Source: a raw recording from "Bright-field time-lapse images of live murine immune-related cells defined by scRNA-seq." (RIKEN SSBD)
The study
The depositors filmed single live mouse cells, then isolated each with an automated cell picker and profiled it by single-cell RNA sequencing, which gave its type. One set covers three cell lines (T cell, leukemia, hematopoietic progenitor); another covers primary blood CD4+ T, CD8+ T and B cells.

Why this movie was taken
It is one of many recordings pairing a live cell's appearance with its sequenced type, and was not chosen for any event. This cell was assigned to the leukemia line; the three lines were apparently imaged as a mixture (inferred from the file name). Greyscale bright field, 20x objective, one focal plane, no fluorescent marker; brightness is optical contrast and depends on focus. 30 frames, 1 min apart, 0 to 29 min. The field is a 32 x 32 µm crop, enlarged 4x from 100 x 100 px (0.08 µm per pixel as shown; real detail is coarser), with fixed contrast. The crop appears re-centred on the cell in each frame, so travel cannot be measured and surrounding objects may shift because the crop moves. Any other cell in view is of unknown type. No treatment or stimulus is recorded; medium, temperature and substrate are unknown. No scale bar or clock is printed.

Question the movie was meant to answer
What do the outline, surface and internal texture of a live leukemia-line cell look like over about half an hour, and do they change?

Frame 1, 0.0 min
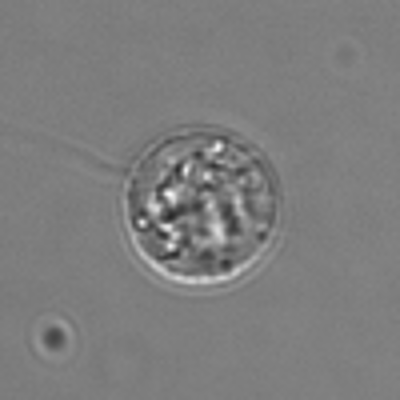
The subject is a single mouse leukemia-line cell, a blood-lineage cell that normally lives suspended in medium. In cells of this kind, an actomyosin cortex under the plasma membrane holds the body round against internal pressure, while motors and diffusion keep organelles moving around a large nucleus. Without any label or stimulus, the movie asks how steady that outline and interior stay over half an hour, in a cell whose type was later assigned by sequencing.

At the start the cell is rounded and apparently intact. Its smooth, nearly circular edge, about 12 µm across, shows no blebs, ruffles or broad lamella, so cortical tension probably dominates and the cell is at most weakly attached. Strongly refractile granules crowd the cytoplasm, including one sharp bead close to the membrane. They are probably vesicles, lysosomes or lipid droplets, with mitochondria adding to the texture, but contrast alone cannot identify them. No clear nuclear boundary stands out, so cell-cycle stage cannot be read.

One thin strand, at least 10 µm long, meets the cell's flank and runs out of view. It may be a membrane tether or retraction fibre anchoring the cell, or simply a fibre touching it; whether it stays with the cell will help decide.

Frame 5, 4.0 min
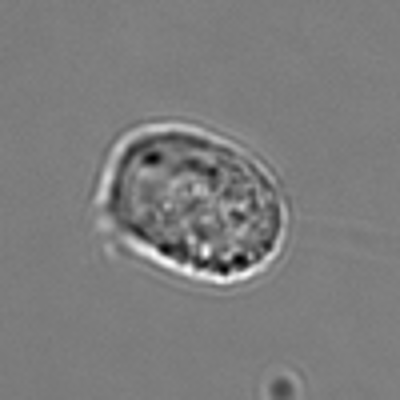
The cell breaks symmetry and polarises, most likely switching from a resting sphere to amoeboid crawling. It stays round through 1 min. By 2 min a faint membrane veil appears on the flank where the strand met it, ruffles spread there by 3 min, and the body pushes in behind them. By 4 min it is egg-shaped, about 15 µm long, with a broad front. In other leukocytes, Rac-driven actin assembly builds such a front while RhoA-myosin contraction squeezes the rear; that is probably happening here.

Granules become sparser near the front and crowd one flank and the rear, though their turn from bright to dark may be focus.

A nearby particle and the faint background slip rearward together by about 18 µm, nearly all after 1 min. The particle is therefore fixed to the dish and the cell itself is travelling, at roughly 5-8 µm per minute.

Faint strands now trail from the rear, a few micrometres to the side of where the first strand lay, so they are perhaps retraction fibres rather than that strand crossed over. The earlier picture of a tension-dominated, weakly attached cell held for only about a minute.

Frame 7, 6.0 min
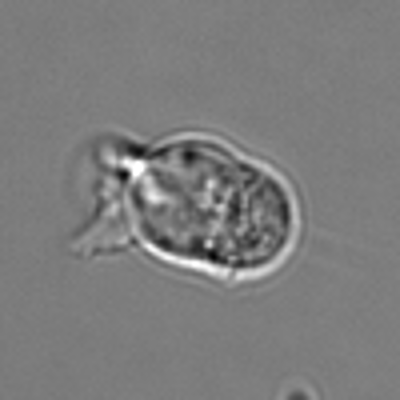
The cell replaces its broad, rounded front with a thinner, ruffling one, and forward travel nearly stalls meanwhile. At 5 min the front draws back and folds into an oblique ridge. By 6 min a thin, fan-like sheet reaches about 5 µm ahead of the body, joined at one corner by a thick, strongly refractile fold. In other leukocytes, branched actin pushes out such sheets, and those that fail to adhere lift and fold back as ruffles; this cell is probably doing the same, though the sheet's attachment cannot be judged in one focal plane.

The body behind shortens from about 15 to 13 µm and gains shallow indentations on both flanks, perhaps from local cortical contraction or from granular cytoplasm bulging behind a stiffer nucleus. Refractile granules remain concentrated toward the rear.

The nearby particle shifts little relative to the body, unlike its earlier rapid passage, so protrusion and body translocation appear uncoupled here. Faint strands still trail from the rear, which keeps the polarity axis unchanged.

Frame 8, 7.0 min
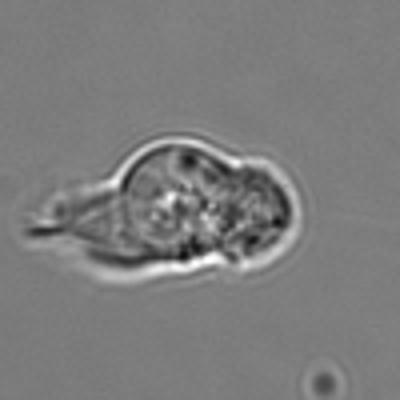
The cell consolidates its ruffling sheet into a longer, tapered leading protrusion while squeezing its body into two lobes. The refractile corner fold is gone; within a minute the fan becomes a wedge reaching about 8 µm ahead of the rounded body, ending in a narrow, thick tip, and the whole cell lengthens from about 18 to 22 µm. One flank of the protrusion now runs smoothly into the body edge, so cytoplasm is probably entering what was only a thin sheet.

The shallow flank indentations deepen and line up as a waist about 7.5 µm wide. The rear lobe is granular with an irregular edge, resembling a leukocyte uropod; myosin contraction there could push contents forward, and bright granules do appear farther forward than before, though focus may contribute. A smoother, rounded outline in the front lobe might be the nucleus.

The nearby particle slips about 2 µm rearward relative to the cell's rear, which suggests that slow forward travel has resumed, if the particle is stationary.

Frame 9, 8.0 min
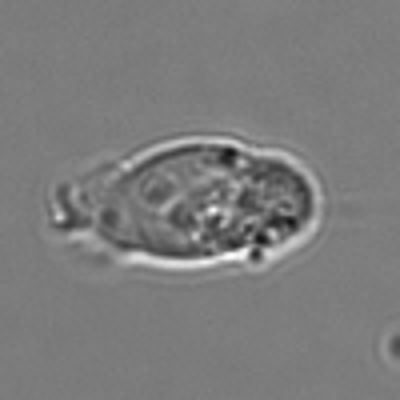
The cell turns last minute's wedge into body: cytoplasm fills most of it, so the body lengthens from about 14 to 18 µm while total length stays near 22 µm. The nearby particle, which stays fixed to the dish, slips about 4 µm rearward relative to the cell's rear, so front and rear advance together by 4-5 µm. In other leukocytes, rear contraction and new frontal actin can be balanced this way.

The waist relaxes to about 8.5 µm as the outline becomes a smooth teardrop, so the constriction eases while the front fills. The leading tip is now a short, folded ruffle. Granules pack the rear half and leave the front clearer, so last note's forward shift of bright granules did not persist.

Smooth rounded outlines up to 3 µm across now lie near the front, perhaps macropinosomes from closing ruffles, other vacuoles or parts of the nucleus; focus may have revealed them. A bead about 1 µm wide bulges at the rear flank, perhaps a granule or small bleb.

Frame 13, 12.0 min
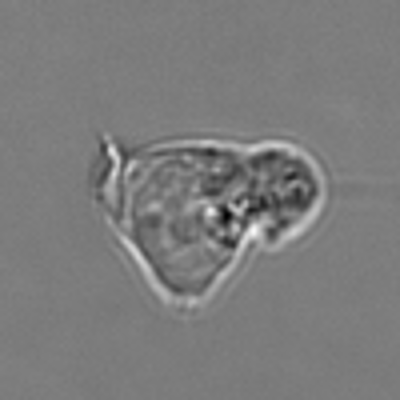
The cell finishes an advance and then stops, while its front keeps re-forming and finally swells sideways. It moves about 6 µm by 9 min but only 1-2 µm per minute or less from then to 12 min, so actin-driven protrusion is probably competing among sites without pulling the body along. The folded tip opens into a ruffled sheet by 9 min and a faint fan reaching about 5 µm ahead at 10 min, tilted toward one flank. By 11 min the fan has largely faded, and at 12 min only a thin, refractile fold remains; the sheet has probably lifted or folded back, though focus could hide part of it.

Between 11 and 12 min the opposite flank pushes out 3-4 µm into a blunt corner filled with granule-poor cytoplasm. This may be a new pseudopod and the start of a turn; its straight edges suggest membrane pulled taut.

The waist returns at 9 min and remains near 7 µm. It isolates a granular rear lobe resembling a uropod, with refractile granules crowding the neck. The trailing strands persist along the path already covered, so the original rear is retained.

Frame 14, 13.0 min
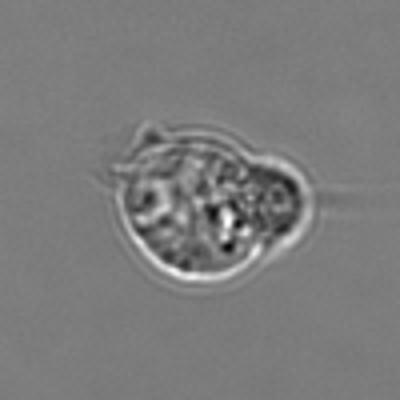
The cell retracts its new side pseudopod and rounds up, so cortical contraction has probably overtaken protrusion. Within a minute the blunt, straight-edged corner becomes a smooth arc, and total length falls from about 18 to 16 µm. The corner therefore did not start a turn, as I had suggested; most likely it failed to adhere firmly or lost its actin support, and tension pulled it in.

The smaller outline suggests that the cell has become thicker, which could partly explain the more coarsely textured interior, though a focus change would look similar. Granules now extend into the formerly clearer front. A small tent-like fold and fine spikes remain at the leading end, probably remnants of the ruffle.

The rear lobe shortens to about 5 µm and its notch shallows, perhaps as contents move into the main body. Refractile granules still cluster ahead of the neck, and strands still trail from the rear, so polarity survives this partial rounding.

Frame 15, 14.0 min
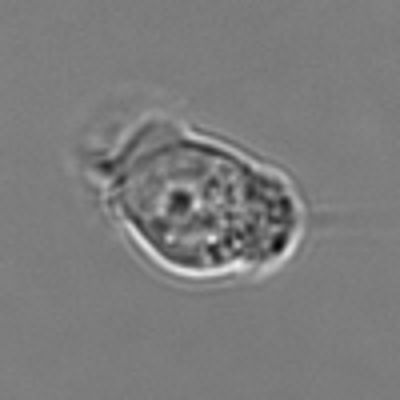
The cell restarts protrusion at its old leading end, so the partial rounding was a brief pause and the polarity axis survived it. Within a minute the small tent-like fold gives way to a raised ridge, with a faint fan spreading about 4 µm beyond it. Branched actin is probably rebuilding the sheet here, while the ridge may be an earlier ruffle or the base of the new one. The body narrows and its flanks straighten toward the fan, which suggests membrane drawn forward under tension, although the body itself has not clearly lengthened.

Granules again pack the rear half and leave the front smoother, so their forward spread at 13 min was short-lived or partly a focus effect. The bright cluster ahead of the neck is no longer distinct. A round, dark spot about 2 µm wide with a bright rim now sits in the smoother front half; it could be a nucleolus in a forward-lying nucleus, or a vacuole.

The rear notch stays shallow, and strands still trail behind.

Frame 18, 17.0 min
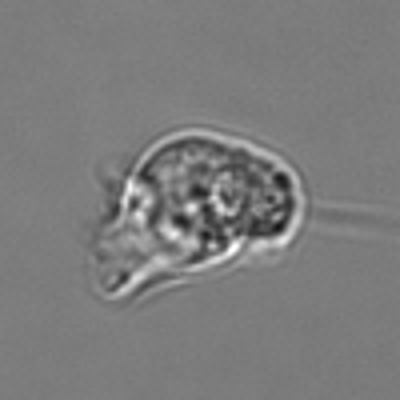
The cell lunges forward and then turns: the whole body moves about 7 µm between 14 and 15 min, after which one side of its broad front wins and the other collapses with little further travel. The rear edge follows the lunge by a similar distance, so rear contraction probably keeps pace with the opening sheet. By 15 min the fan has opened into a sheet roughly 11 µm across, with a folded horn at each end and a straight, taut flank. A minute later one horn's side has become a smooth, granule-poor dome, and the ruffles have gathered at the opposite corner. By 17 min the dome has shrunk into the body contour, and that corner has grown into a tapered, folded protrusion about 7 µm long. In other leukocytes, competing fronts share limited actin machinery and membrane, so one tends to suppress its rivals; that is probably happening here. The dome could instead be a bleb-like pressure bulge.

The waist deepens to about 7 µm at 16 min, then partly relaxes, perhaps helping move cytoplasm forward. The granular rear lobe and trailing strands persist, so the axis I called preserved at 14 min is now bent at its front. The dark, rimmed spot cannot be followed reliably, leaving its identity open.

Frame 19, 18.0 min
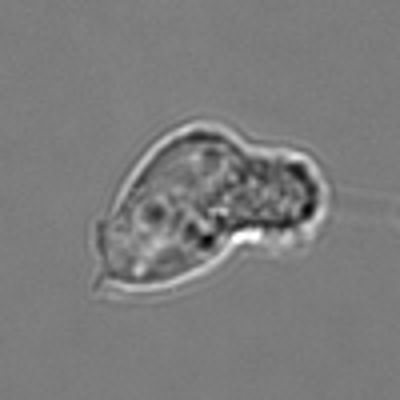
The cell fills its winning protrusion with cytoplasm, bending the body toward that side. Within a minute the tapered, folded corner becomes part of a smooth, granule-poor front lobe about 10 µm wide, angled away from the rear lobe, and total length rises from about 18 to 20 µm while the body advances about 2 µm. This repeats the sheet-to-body conversion at 8 min. Most ruffles are gone, leaving a lip about 1 µm deep and a short spike, so frontal actin assembly has probably slowed, though focus could hide a thin sheet.

The waist now indents both flanks, near 7 µm wide, and sets off a longer, densely granular rear lobe. Myosin contraction there could be driving fluid cytoplasm forward while larger organelles lag; a nucleus occupying the front lobe would also exclude granules. A strongly refractile fold at the neck and beaded membrane along the rear flank suggest slack membrane gathering as the rear narrows.

A dark, rimmed spot about 2 µm wide again lies in the front lobe, but cannot be matched to the earlier one. The trailing strands persist, fainter.

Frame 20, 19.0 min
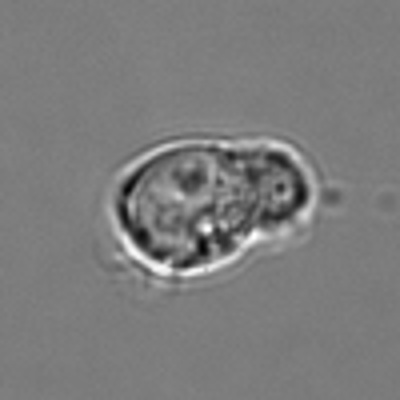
The cell draws its rear up toward its front and becomes a compact oval, so rear contraction has probably caught up with protrusion. Within a minute total length falls from about 20 to 16 µm, yet the leading end does not fall back relative to the dish: the rear edge advances about 3-4 µm, and the smooth front lobe broadens slightly beyond the old lip. The frontal lip and spike disappear, and only faint folds remain where the old leading corner was, so the angled lobe has been absorbed rather than hauled in. The refractile fold at the neck shrinks and the waist shallows, as if rear contents are moving forward, but a granular rear lobe about 5 µm long still marks the old axis.

A smooth, granule-poor compartment with a curved edge now stands out in the front lobe, holding a dark patch about 2 µm wide. This favours a nucleus with a nucleolus over a vacuole, though focus may have revealed it.

Behind the rear, two rounded spots lie where the strands ran. They may be membrane beads on collapsing retraction fibres, or unrelated particles.

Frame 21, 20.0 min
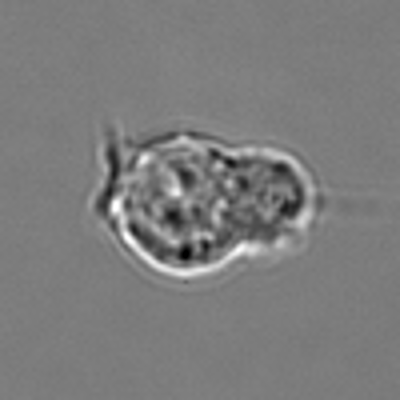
The cell restarts protrusion after another brief rounding, but on the opposite side of its front from the collapsed corner. Within a minute, a thick upright fold about 7 µm long rises along the leading end. A narrow, clearer gap separates much of it from the body, and a thin membrane edge runs back from there to a small peak on the flank. Branched actin has probably pushed out a sheet whose margin lifted as a ruffle, with the peak marking membrane pulled taut. This again fits competition among frontal sites, with the dominant site swapping sides.

The body itself stays near 16 µm long; its front lobe becomes rounder, and one side of the neck notches more sharply ahead of the granular rear lobe. The smooth compartment's edge is no longer clear, and two dark patches now lie in the front lobe. They could be two nucleoli, but a focus shift or overlying granules would look similar.

The two spots behind the rear give way to a faint continuous strand, so they were not stable beads at fixed sites, and the trailing connection apparently persists.

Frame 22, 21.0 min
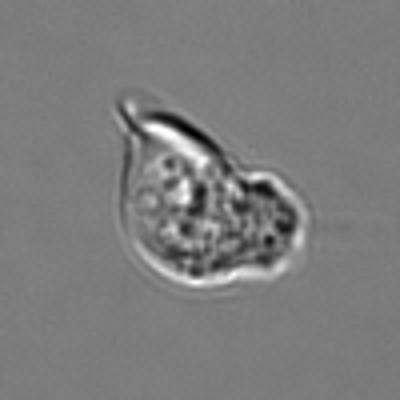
The cell gives up ground at its leading end and gathers its front into a single taut corner on the side that won at 20 min. Relative to the dish the leading edge falls back 3-4 µm while the rear edge holds, so the body takes its first clear backward step, about 2 µm. Within that minute the upright fold is replaced by a thin, smooth front margin, and the gap behind it becomes continuous with granule-poor cytoplasm. Actin has probably extended the sheet sideways toward this corner, leaving only a folded tip about 3 µm long. Total length is about 17 to 18 µm.

The peaked flank becomes a strongly refractile edge about 8 µm long from near the tip to the neck. Its contrast is the reverse of the rest of the rim, so this flank is probably lifting out of the focal plane while the rear stays down. The neck notch stays sharp there but shallows opposite, and the rear lobe remains densely granular.

A faint ring about 2 µm wide near the front may be a macropinosome or other vacuole. Several dark spots, some small, now lie in the front lobe, which weakens the two-nucleoli reading, though focus could contribute. The trailing strand is barely visible.

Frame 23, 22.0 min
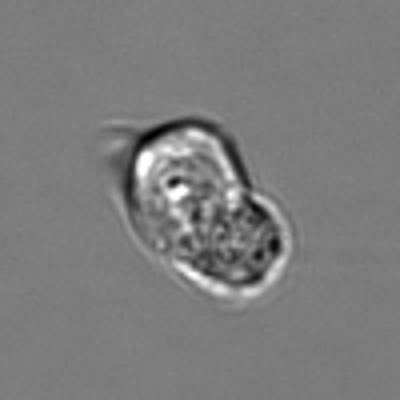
The cell keeps backing up and draws its taut corner into a thick, blunt front lobe, so contraction has probably overtaken protrusion at the old front. Within a minute the body moves about 3 µm further back along its path, and the rear edge now shifts backward too, by about 2 µm. The folded tip disappears and the main body shortens to about 16 µm. The refractile margin spreads round the whole front lobe with reversed contrast, while the granular rear keeps its usual rim. The front lobe has therefore probably risen or grown taller, since a change of focus alone would have altered both ends. A faint, streaked veil still reaches about 2-3 µm beyond the old corner, probably a thin remnant or newly forming sheet outside best focus.

The neck notch persists on one flank while the opposite flank smooths, leaving the front lobe bent relative to the granular rear.

The faint ring is no longer identifiable, and a compact dark-bright body about 2 µm wide now dominates the front lobe. It could be a refractile vesicle or granule, so it does not settle where the nucleus lies.

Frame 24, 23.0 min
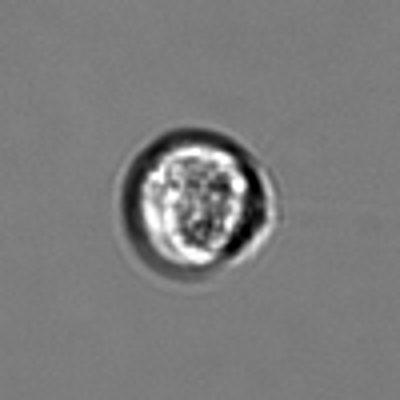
The cell abandons its elongated crawling shape for a nearly circular outline about 12 µm across, unlike the partial roundings at 13 and 19 min, while backing another 4 µm. Within a minute the neck and frontal veil disappear. The front had already been lifting, and the broad dark rim now runs almost all the way round with a strongly refractile inner ring, so most of the cell probably stands higher than before. It may have tipped up on its rear end, so that we look along its long axis; alternatively, cortical tension pulled it into a sphere as front attachments let go. One focal plane cannot separate these.

Rounding is not quite complete: a shallow angular corner with a thin membrane edge and ordinary rim contrast remains near the old rear and faces the trail, so the rear is probably still low and may still be attached. The granules no longer separate front from rear, and the compact refractile body is no longer recognisable. The trailing strand is at the limit of visibility.

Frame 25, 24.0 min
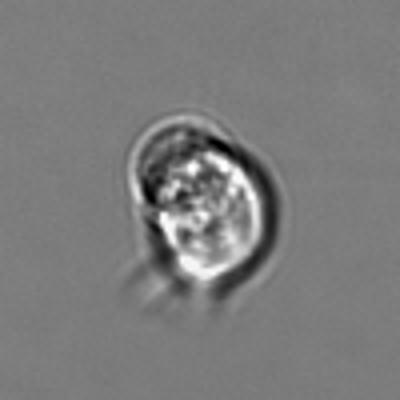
The cell swings past its old rear: within a minute its centre moves about 10 µm, back over the ground it had crossed and to one side, faster than any earlier step. It lengthens from about 12 to 15 µm as a smooth-edged, finely mottled dome about 3 µm deep appears on the trailing side, set off by a sharp notch. The dome lies within about 2 µm of where the angular corner of the rear was a minute before. It is therefore probably the old rear lobe, still near its attachment, with the body tipped or rolled over to its other side. A bleb or a new pseudopod could look similar.

The dome keeps ordinary rim contrast while the body has a broad dark rim, so the two lie at different heights, as a tilted cell would. Beside the far end of the body, blurred streaks fan out about 3-4 µm. They are probably a ruffled veil lying outside best focus, although retraction fibres are possible.

Such a fast step could include passive drift or rolling of a partly detached cell; active crawling cannot be read from this frame alone.

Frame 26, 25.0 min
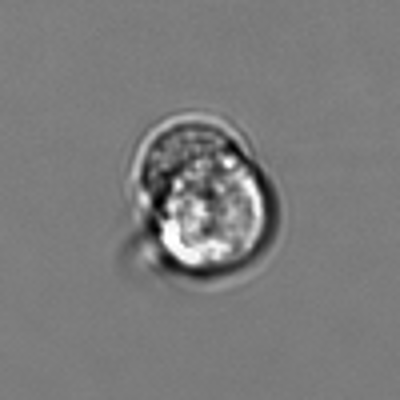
The cell pauses, moving less than 1 µm, and keeps its dome as a distinct lobe while the main body contracts into a rounder ball about 10 µm across. Total length falls slightly, from about 15 to 14 µm, so tension in the body is probably holding cytoplasm in the lobe. A notch now indents both flanks at the lobe's base.

Fine mottling is now clearer throughout the lobe and about as coarse as in the earlier granular rear, although focus contributes. With its persistence for a second minute in the same place, this fits a retained rear lobe better than a pressure-driven bleb. A curved dark boundary separates lobe from body, probably the edge of a taller body overlapping a flatter lobe, since their rims still differ in focus.

The streaked veil shrinks to a blurred patch beside one flank, so it has probably been largely withdrawn or lies further out of focus. A strongly refractile crescent thickens opposite the lobe, perhaps gathered granules or a steep margin. The lobe marks one end of a front-rear axis that points back the way the cell came.

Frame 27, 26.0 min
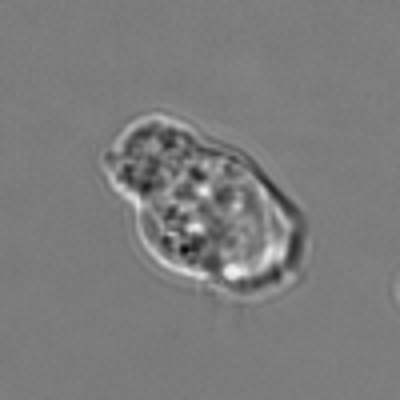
The cell sets off in the opposite direction: within a minute it moves about 9 µm further back toward its starting place, with a two-lobed shape much like its earlier crawling form. It lengthens from about 14 to 18 µm and settles lower, as the broad dark rim thins and the bright crescent shrinks to a bead about 1.5 µm wide. Much of that crescent was therefore probably a steep margin, although refocusing contributes.

The dome becomes a narrower, granular lobe about 5 µm long, with a neck near 7 µm and a small pointed tip, and it trails. The opposite, leading end is angular, with a doubled, folded margin probably marking a forming front. Granular rear and smoother front thus keep their relation to each other but face the other way from the outward crawl. The simplest reading is that the cell turned about its old rear; organelles streaming into a newly made rear would look similar.

Just inside the front, a smoother, granule-poor region with a curved edge may be the nucleus. The blurred veil is gone, leaving faint streaks beside one flank, possibly retraction fibres.

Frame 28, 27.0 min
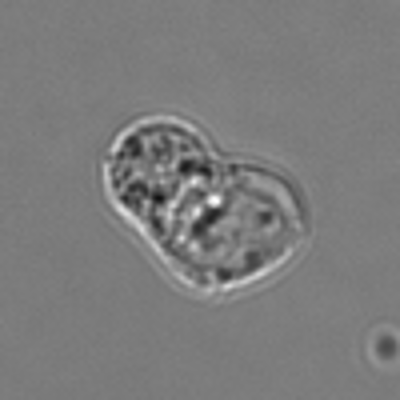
The cell continues its return, about 3-4 µm in this minute, and partitions its contents more clearly, probably as its front fold settles and granular cytoplasm gathers in the trailing lobe. The doubled frontal margin becomes a smooth, blunt contour lined inside by a clear band about 1 µm wide, and the dark rim and bright bead disappear. Frontal ruffling has therefore paused, and the front has probably flattened further, although focus could contribute. Total length falls slightly, to about 17 µm.

A small particle comes into full view ahead, about 2 µm from where the one passed in the first minutes had lain. It is probably the same one, which fits a cell retracing its path.

The granular lobe swells to roughly 8 µm across and loses most of its pointed tip. Its notch deepens on one flank while the opposite flank becomes straight, so the constriction is being remodelled rather than simply tightened. That leaves the lobe less like a squeezed uropod, although it still trails.

A smooth compartment with a curved edge now fills much of the leading lobe, with refractile granules packed along its inner side. This strengthens the case for a nucleus excluding organelles; the dark spots within could be nucleoli or overlying granules.

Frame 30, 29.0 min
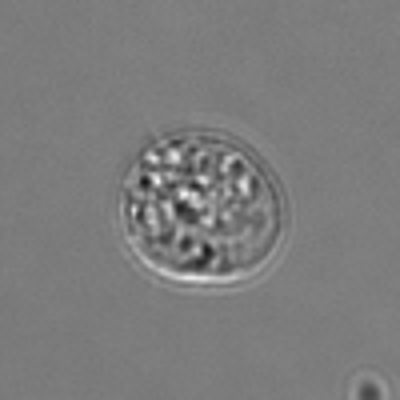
The cell dismantles its two-lobed shape and finishes as a near-sphere, so cortical contraction has probably overtaken protrusion once more, even as it moves on by about 2 and then 4 µm. Most of the shape change takes one minute: by 28 min the neck is gone and the 17 µm body is a compact oval about 14 µm long. A refractile fold on one flank and a thin fringe on the opposite side then suggest slack membrane being gathered. By 29 min both have gone, leaving a smooth outline about 12 µm across, as at the start. Only a faint spike remains on the trailing side. The last step, by an almost round cell, may be partly drift, because the nearby particle also shifts by 3-4 µm.

Coarse granules now spread through most of the cell, sparing a smoother area on the leading side. The presumed nuclear edge is lost, probably beneath overlying granules or through refocusing. The rim is thinner than at 23 min, so how tall the cell became is uncertain.

The cell has retraced more than half of its outward path and lies about 20 µm from where it began. Its intact outline and earlier recoveries favour reversible remodelling over death, though the movie ends before another recovery.

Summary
This leukemia-line cell behaves as an excitable amoeboid cell that crawled out, turned back and rounded up. A contractile cortex favours rounding, while protrusion, probably driven by actin, repeatedly breaks symmetry. Adhesion and molecular activity were not measured.

The cell began as a granular sphere about 12 µm across, with a strand touching one flank. From 2 to 4 min it built a ruffling front there and moved about 18 µm, at 5-8 µm per minute; fixed background marks and a particle slipped past together. By 7 min it reached about 22 µm in length, with a granular, uropod-like rear. It then advanced in bursts (6-9 min, 14-15 min) separated by stalls in which sheets folded back or lost to competing sites, and by 20 min it lay about 52 µm from its start. At 21 min the front gave way and the body began backing up. The front lifted, the outline became circular at 23 min, and the body swung past its old rear at 24 min. At 26-27 min a two-lobed cell travelled back with its granular lobe trailing, and it finished nearly spherical at 29 min, about 20 µm from its start. Its intact outline and earlier recoveries favour reversible remodelling over death.

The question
The movie answers clearly for outline and partly for surface and interior. The outline changes greatly within single minutes: smooth sphere (0 and 29 min), angular two-lobed crawler (12 min), shortened two-lobed form (19 min) and thick-rimmed circle (23 min), the last perhaps a cell tipped on end. The surface alternates between smooth contours and folds, veils or spikes; 12 min shows a frontal fold, but thin sheets can leave focus. Inside, refractile granules usually concentrate toward the rear when the cell is polarised (12 min) and spread more widely when it rounds (0, 29 min). A probable nucleus shows at 19 min, but focus changes prevent firm organelle identification. Two other cells assigned to this line differed: one stayed mostly compact and moved little, and one was rounded for about 15 min before becoming two-lobed and crawling. A few cells cannot show what is typical.

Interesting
1. A strand lay ahead of the cell only at the start. Later none was visible ahead, while a faint line remained behind along the path crossed. The cell probably laid it down, as retraction fibres, rather than following a fibre. Confidence is moderate. Test with a membrane dye to see whether the line is cell membrane.

2. The return began after the front lifted, and the lobe left trailing appeared within about 2 µm of the old rear. The cell may have turned about an attached rear, keeping its polarity while reversing direction. Neutrophils often make U-turns rather than repolarise, and rear myosin II limits reorientation (PMC8595366). Confidence is high for the reversal of travel and low to moderate for the mechanism, since drift, rolling or a new rear remain possible. Test with three-dimensional imaging of myosin and F-actin reporters, with and without ROCK inhibition.

3. A smooth compartment often lay ahead of the granules (19, 27 min), on both legs of the journey. This suggests a forward nucleus and organelle-rich rear; leukocytes often carry the nucleus forward (PMC12307229), and lysosomes move to the uropod in motile ones (PMC8184920). Confidence is moderate. Test with live DNA, lysosome and mitochondrial dyes, then disrupt microtubules to see whether the sorting persists.

